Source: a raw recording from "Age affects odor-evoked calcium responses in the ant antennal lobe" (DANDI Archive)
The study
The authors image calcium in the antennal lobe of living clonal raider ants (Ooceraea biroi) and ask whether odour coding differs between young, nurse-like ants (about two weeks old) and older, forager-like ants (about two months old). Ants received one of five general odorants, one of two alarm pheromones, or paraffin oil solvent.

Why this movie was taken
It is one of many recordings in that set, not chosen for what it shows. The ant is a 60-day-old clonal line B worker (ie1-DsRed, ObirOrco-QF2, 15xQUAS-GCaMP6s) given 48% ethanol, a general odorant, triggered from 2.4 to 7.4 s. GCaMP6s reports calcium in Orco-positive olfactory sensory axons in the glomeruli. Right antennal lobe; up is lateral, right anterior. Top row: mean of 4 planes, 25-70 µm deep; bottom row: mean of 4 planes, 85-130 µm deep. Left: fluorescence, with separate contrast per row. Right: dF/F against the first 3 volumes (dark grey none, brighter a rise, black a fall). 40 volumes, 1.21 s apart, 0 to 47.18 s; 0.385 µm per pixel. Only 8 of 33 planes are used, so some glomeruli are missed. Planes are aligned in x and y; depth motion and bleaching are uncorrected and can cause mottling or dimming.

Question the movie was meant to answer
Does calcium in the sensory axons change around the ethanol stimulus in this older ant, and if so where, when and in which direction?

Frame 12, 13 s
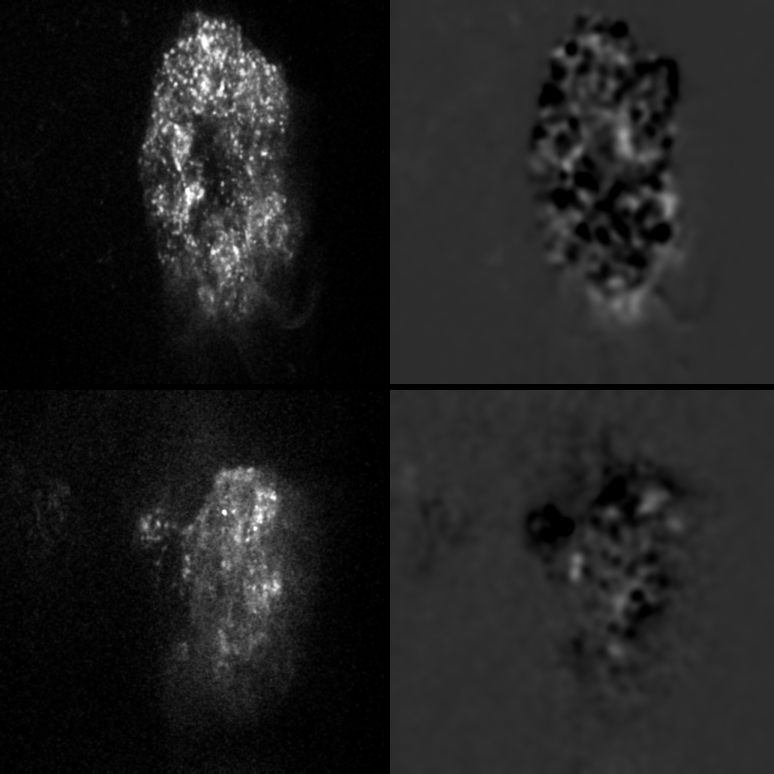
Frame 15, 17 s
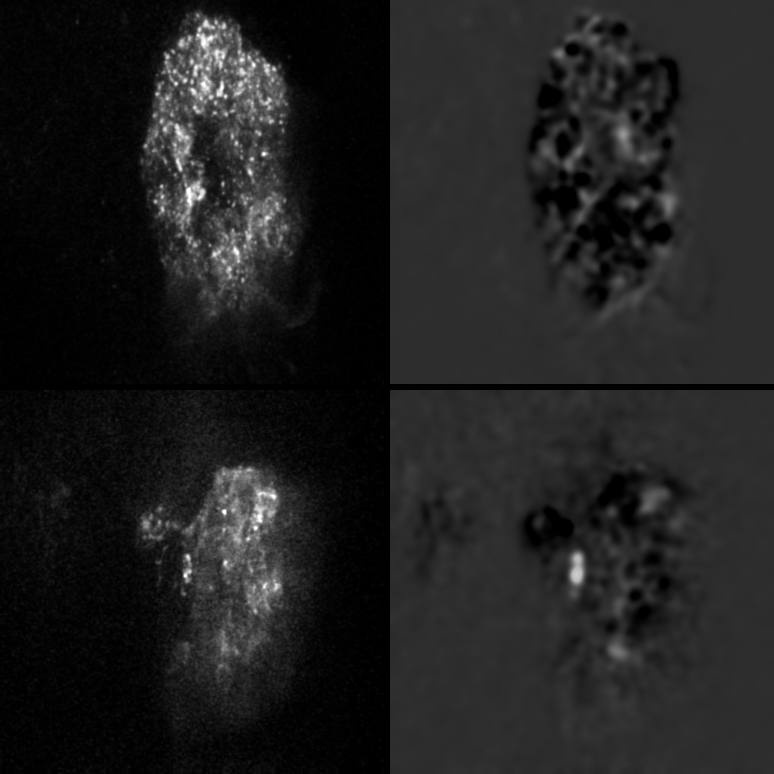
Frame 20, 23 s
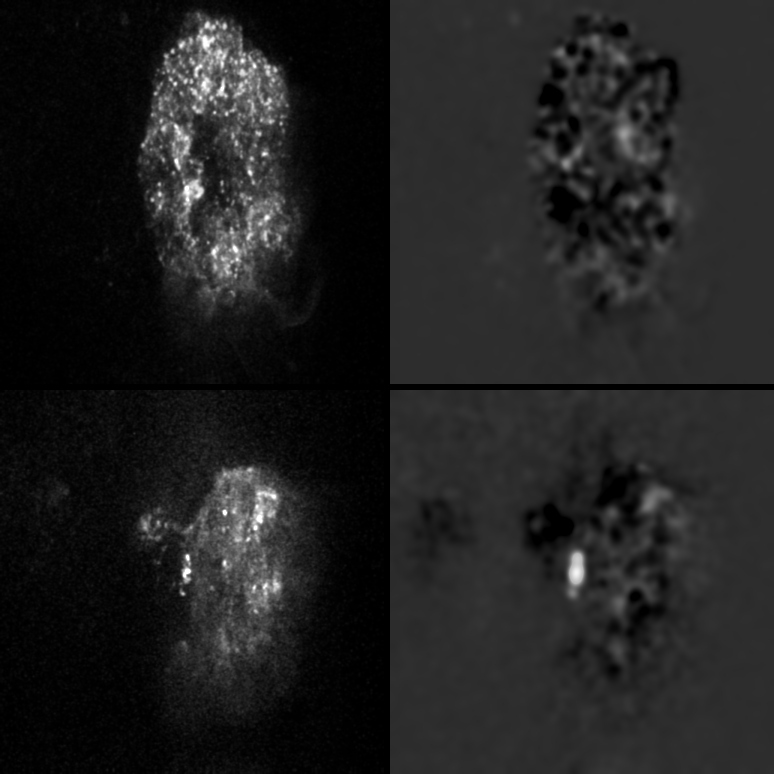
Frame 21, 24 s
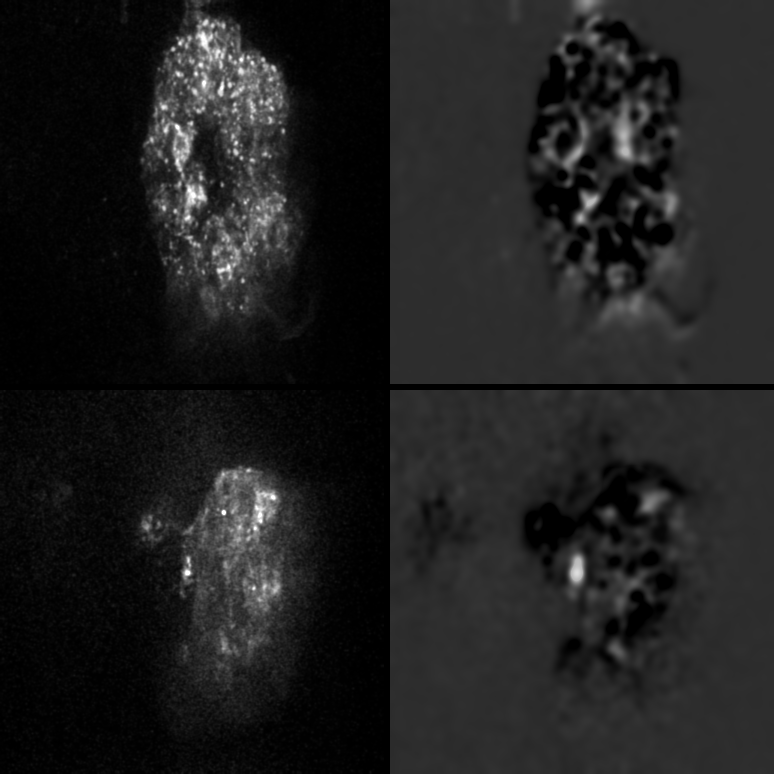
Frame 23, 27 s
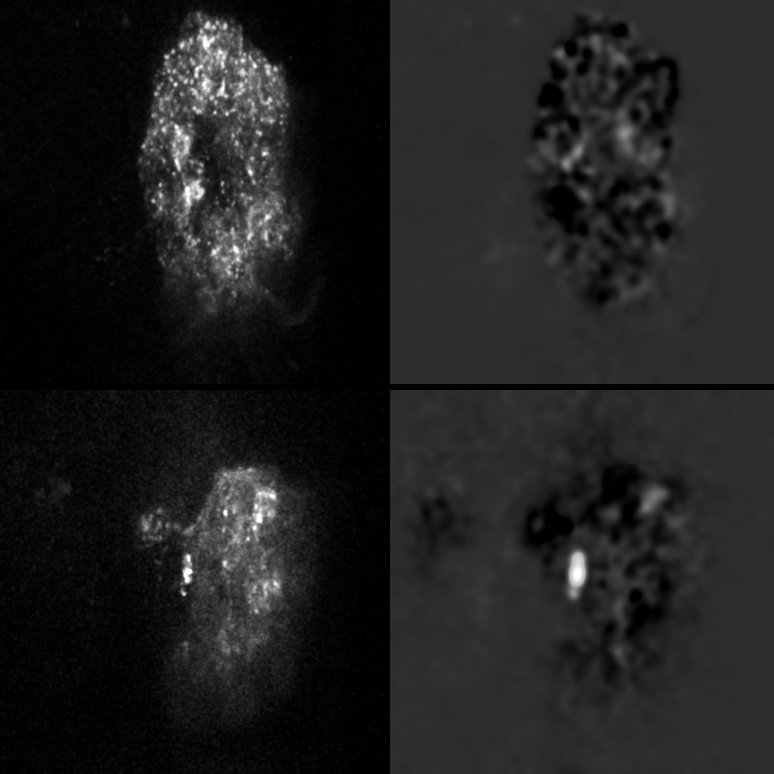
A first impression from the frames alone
A small axon column brightens about threefold after odour offset and does not decay. Seen: the column is absent or below baseline through 12 s. It appears as discrete puncta at 13 s, reaches about 1.8 times its start by 17 s and about 3 times by 36 s, then holds level to 47 s. It dips at the 24 s jolt and recovers. It is brightest when the shallow lobe is near its starting position, where no column was seen at first. Known: GCaMP6s decay alone cannot sustain a plateau this long. Inference: the axons may hold lasting calcium (spontaneous, rebound, modulated by local neurons, or from injury or strain, since onset coincides with a depth shift), or a bright structure may have drifted locally into the planes. Onset about 6 s after odour offset argues against direct ethanol drive, and my notes record that a second ethanol recording did not repeat it.

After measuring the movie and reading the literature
Tiny axon patch brightens late and stays bright
In one recording of six, from one living ant, a patch of nerve endings about a hundredth of a millimetre long in the smell centre brightened at least fivefold about six seconds after an odour puff and stayed bright to the end; whole-lobe movement does not explain it, but its cause was not tested.

Three tests this claim needs could not be run: following the column through all 33 planes, checking a calcium-insensitive channel, and placing the trials in order. What follows is one event in one of six movies.

Sensory axons in the ant antennal lobe usually brighten when an odour arrives and fade later. Here a patch about 12 by 4 µm, on the posterior edge of the deep lobe, stays at baseline through the ethanol pulse and for about 6 s after it. It jumps between 12 and 15 s, climbs until about 36 s and stays high. The raw mean rises about fivefold, a lower bound because a third of its pixels clip. The first reader's timing, dip and plateau hold; threefold was too low.

The main worry is movement. The lobe shifts in depth at 4.8 s and slowly returns. Yet when surrounding tissue again looks as alike as consecutive frames do, the patch is 2.6 to 4.9 times brighter, whichever of five neighbourhoods is used. Nothing else in the deep lobe changes as much at matched depth, and neighbours move a pixel or less. Against this, depth components alone fit 80% of the trace, one component barely overlaps between dark and bright frames, the early pattern is weak and two shallow posterior sites also change late.

The display averages four planes 15 µm apart. Averaging dilutes a change in one plane, so it would not invent a rise at a fixed depth; but skipped planes could hide a bright structure that enters by purely local movement. I give that about 15%.

The cause is untested. Ethanol is a poor candidate: 0 of 3 other ethanol movies show a late plateau, although the site was registered only in the same ant. There it is bright from the start and fades to 0.69; in the pheromone movie it is dim and fades to 0.75, so the fade says little. Spontaneous activity and local damage or strain remain the leading ideas and cannot be separated.

Lasting signals are not unusual here: a prompt pheromone response in the same ant persists to 47 s, and a young ant has a weaker second peak. What differs is the late, isolated onset. The nearest paper opened reports off and prolonged responses in fly receptor axons. Pupal spontaneous events and brief injury signals are further away. The source paper averages frames 9-14 and requires repeated responses, so its analysis would not single this out. One event without those tests keeps the interest modest.

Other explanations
1. Rigid depth drift of a constantly bright structure: about 5%. For: brightness jitters with depth; depth PCs alone fit 80% of variance. Against: 2.6-4.9x at matched states, in five neighbourhoods.
2. Local non-rigid entry of a bright structure between displayed planes 15 µm apart: about 15%. For: a bright cluster at the registered site in 43173 at another depth; PC2 separation; early pattern weak; other posterior sites changing. Against: neighbours a few µm away return to matching views while the column does not.
3. Late or off response to ethanol: about 10%. For: such responses exist in fly receptor axons (PMC5960692). Against: onset about 6 s after trigger offset, nothing during odour, 0 of 3 other ethanol movies. One trial cannot rule it out.
4. Local damage, strain or photodamage: plausible, perhaps 30%, untested. For: step, climb, no decay; surgery through the cuticle. Against: structured puncta at the site in 43173, but trial order is unknown.
5. Spontaneous activity, antenna contact or contamination driving one receptor type: about 30%, untested.
6. Non-calcium brightening (photoproduct, autofluorescence, swelling): about 10%, untested; no second channel.
7. Duplicated frames: excluded (smallest mean difference of any pair 2.87 grey levels). Display scaling: contrast is fixed within the movie; clipping only lowers the rise.

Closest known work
Nearest opened: PMC5960692 (opened in part): fly receptor axons show off and prolonged calcium responses; most positive responses reach baseline within a 20 s recording. Same: axon calcium after odour offset. Differs: odour- and glomerulus-specific and linked to odour. Left as new: one isolated onset about 6 s after offset, then bright for over 30 s. 
PMC11265976 (opened): same data; does not describe it. 
PMC13733831 (opened; only the abstract available): spontaneous calcium events in sensory neurons of this species with GCaMP6s, in pupae. Same: unprompted activity. Differs: pupal; no adult plateau in the abstract. 
PMC3264548 (opened in part): laser cutting a fly sensory dendrite raises GCaMP about 200% within 2 s, back to baseline within 15 s. Same: fast rise. Differs: decays. 
PMC7677840 (opened in part): injured axons; calcium only discussed. 
PMC6581506 and PMC4735300 (not opened, search abstracts): sustained receptor-axon calcium; prolonged receptor activity after some odorants.

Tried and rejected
Rigid drift, by whole-row and local correlation, PCA and five neighbourhood sizes. Movement of neighbours by block matching (a first try failed on a library argument). The thin medial axons matched least well (early vs late r 0.76).
A looser screen for rises in all six movies gave hits that were depth flicker (16046803, 16046836) or prompt lasting rises: 43008 at (183,289), from frame 6-7, about 118 to 297, still 243-252 at the end; young 16035979, from about frame 5, with a second peak at frames 19-25. In that young ant the second peak is 1.3-1.5x a depth-matched earlier frame; it fails the late-plateau screen and follows a prompt response, so I do not count it as a repeat. Lasting signal as such is therefore not unique here; the late onset is. The strict screen recovers the known column, its positive control.

